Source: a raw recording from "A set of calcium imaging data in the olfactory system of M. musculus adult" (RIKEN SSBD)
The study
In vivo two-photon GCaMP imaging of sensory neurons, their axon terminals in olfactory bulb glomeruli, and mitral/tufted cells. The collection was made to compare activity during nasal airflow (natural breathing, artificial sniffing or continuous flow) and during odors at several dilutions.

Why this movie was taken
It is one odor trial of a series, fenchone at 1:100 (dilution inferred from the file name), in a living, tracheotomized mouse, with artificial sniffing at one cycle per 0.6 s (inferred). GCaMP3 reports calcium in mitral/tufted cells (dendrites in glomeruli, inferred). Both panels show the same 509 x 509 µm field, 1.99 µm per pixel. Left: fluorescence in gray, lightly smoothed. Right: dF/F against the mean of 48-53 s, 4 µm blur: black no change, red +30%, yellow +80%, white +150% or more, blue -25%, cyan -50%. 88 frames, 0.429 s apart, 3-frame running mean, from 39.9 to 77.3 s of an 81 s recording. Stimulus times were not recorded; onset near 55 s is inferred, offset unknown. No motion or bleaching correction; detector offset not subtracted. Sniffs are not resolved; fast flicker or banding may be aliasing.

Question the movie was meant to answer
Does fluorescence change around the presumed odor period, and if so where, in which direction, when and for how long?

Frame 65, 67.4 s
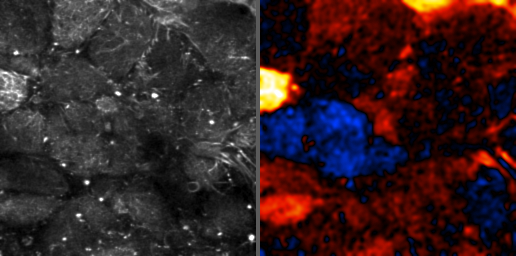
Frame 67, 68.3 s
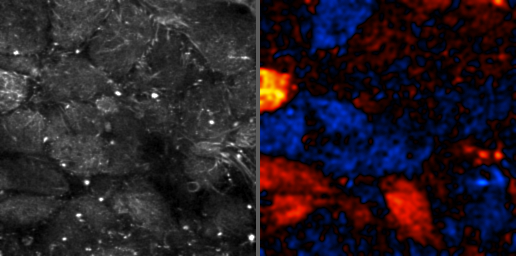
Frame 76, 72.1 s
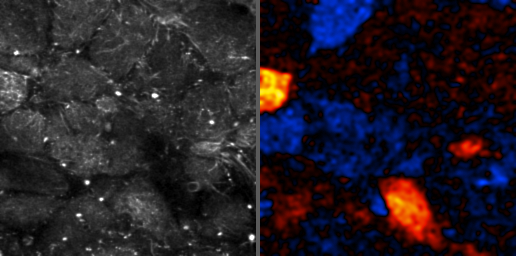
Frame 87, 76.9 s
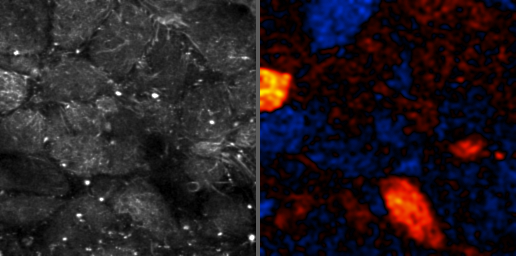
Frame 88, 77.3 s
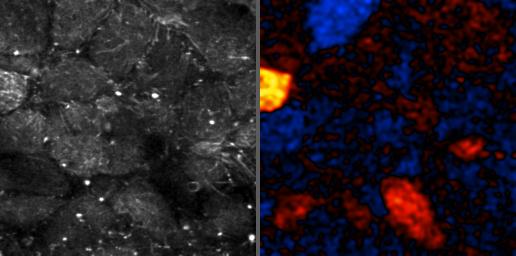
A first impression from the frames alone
A nearly adapted glomerulus is reactivated when the others collapse, then holds a plateau. Seen: its tufts peak near the display ceiling at 56.2 s and fade to about 10% above reference by 67.4 s. They rise to about 25% at 68.3 s and 40% by 68.7 s, in the same territory, while most other glomeruli lose excitation. They then decline only slowly to 77.3 s. The notes report that two repeat trials reach the same post-odor level from a less adapted state. GCaMP3 decay can only lower the signal, so new drive or lost inhibition is needed. Inference: release from odor-driven inhibition, receptor desensitization relieved at falling fenchone concentration, or a sniff-driven airflow response unmasked after odor.

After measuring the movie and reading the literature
Odor ends, and one glomerulus switches back on
When the smell appears to stop, two or three of the mouse olfactory bulb's input units become active again for many seconds, and their activity now follows each artificial sniff with roughly opposite timing.

The cause cannot be tested here: stimulus times are inferred, and no valve, sniff or concentration record, blank, dilution series or sensory-terminal movie is on offer. What can be tested is whether the rise is real, repeats, and follows the sniff.

Fenchone drives an elongated glomerulus to one of the strongest responses in the field, and in this trial it adapts almost completely. Near 67 s most other glomeruli lose excitation within a second or so, the likely odor offset. The elongated one goes from 0.09 at 67.4 s to 0.36 at 68.7 s and stays near 0.4 until about 76 s. The gray panel agrees, the surrounding ring falls meanwhile, and motion across the event is 0.05 px or less.

All three trials reach the same plateau in the same outline. In the two repeats the glomerulus was still well excited and fell first, so its rise is smaller. A small right glomerulus rises from near zero in all three, and the bright left one dips and recovers. Two or three glomeruli are involved, not the field.

The first reader argued that new drive or lost inhibition is needed. That holds. The target carries ripple where 0.6 s sniffs should alias, and its phase runs along scan rows with the sign and roughly the slope predicted for aliased sniffing, in 6 of 6 trial-windows. Between odor and post-odor this phase shifts by about half a cycle in target and left bright in 3 of 3 trials; the weak right one agrees. Without hand selection, 11 of 37 usable parcels flip, all in or beside those two glomeruli, and 24 do not. Persistence alone is not enough: the lower-left glomerulus persists weakly without flipping, and a top-edge one turns up after an undershoot without flipping. Signal level does not explain it.

Could processing have made it? The 3-frame mean spreads the step over about three frames and cuts the ripple to about a fifth, but synthetic constant-phase signals never shifted by more than 0.41 rad. The excerpt stops at 77.3 s, so the end of the plateau is not seen.

My preferred cause, just under even odds, is lingering, weaker fenchone acting on receptor neurons recovering from desensitization; equal plateaus after unequal adaptation favor it, other strong responders that do not persist speak against it. Released inhibition and a central afterimage remain open. Airflow alone is disfavored, since the target was hardly sniff-modulated before odor.

Offset responses are known; the nearest paper I opened is PMC3578271. What is left as new is re-recruitment of an odor-excited mitral/tufted glomerulus in sniff antiphase. Iwata 2017 and Patterson 2013, the most relevant, could not be read, and everything comes from one field.

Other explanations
Release from odor-driven inhibition (about 25%). For: the right small glomerulus collapses by 60 s and rises at offset; strong odor could turn the sniff-locked signal into inhibitory dips, which would invert phase. Against: a clearly suppressed glomerulus (left-mid) stays suppressed to about 72 s and others fall below reference after offset. Not tested: no inhibition was blocked or measured.
Centrally held post-odor activity, 'afterimage' (about 15%). For: post-odor persistence is reported (by title). Against: the ripple is still sniff-locked. Not excluded.
Airflow or mechanosensory response unmasked (about 8%). For: post-odor activity is sniff-locked. Against: other glomeruli already carried the ripple before odor at 0.02-0.03, the target only 0.003-0.011.
Odor rising or delivered again at 68 s (about 4%). Against: most odor-driven glomeruli collapse in that second. Not testable without a valve record.
Motion, focus or display artefact (about 3%). Against: checks and two repeats.
Signal level or indicator saturation causing the flip: against, because in the main trial the late-odor target (0.52) is below the plateau (0.76) yet about 3 rad away.

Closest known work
Nearest opened: PMC3578271 (passages read). Same: calcium rises timed to odor offset in mouse bulb. Differs: juxtaglomerular cells, synthetic dye. Left as new against it: an odor-excited mitral/tufted glomerulus that dips and is re-recruited, and the sniff-phase reversal.
PMC3761593 (Patterson, Lagier and Carleton 2013, 'odor afterimage'; could not be opened; citation seen): by title the closest; whether it shows a trough and rise, or a phase change, is unread.
PMC6397952 (passages read): mitral/tufted cells signal concentration steps; 46 of 49 responses follow the sign of the step, so fire less on a decrement, opposite to this rise.
PMC4672005 (passages read): adaptation and lower concentration change mitral/tufted responses alike; latency changes are milliseconds, not half a cycle.
PMC3610170 (passages read): apparent offset responses from sniff bursts in awake mice; unlikely if sniffing here is artificial and fixed (inferred).
PMC7198493 (passages read): depolarization-induced silencing of receptor neurons, mostly without OMP; a possible mechanism only.
PMC4585128 (opened, no match): abstract concerns peripheral habituation.
PMC5719977 (opened, only a citation matched), PMC4219419, PMC8127944, PMC12236928: nothing like this in the passages returned.

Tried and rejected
Motion and focus; colour-scale artefact (gray panel agrees) and spill-over (ring falls), a check. Ripple as a genuine slow rhythm: rejected by row-phase slope in target and left bright; the top-left glomerulus was inconsistent after odor (-0.008, -0.013, +0.006), its ripple there being at noise level. Flip from detrending or fit frequency: three polynomial orders and three frequencies keep target and left bright at 2.3 rad or more; right small falls to 1.93 in one trial. Flip from averaging: synthetic constant-phase ripple shifts by at most 0.41 rad. Pump timing change: controls keep phase. Went against or was uninformative: field-wide spectrum dominated by slow trend; 2 parcels with intermediate shifts, one flipped edge parcel with no persistence (-0.02, next to the target), and unflipped strong responders. First parcel run crashed after the row test and was redone. Not testable: dilution, duration, blank, valve timing, sensory terminals.

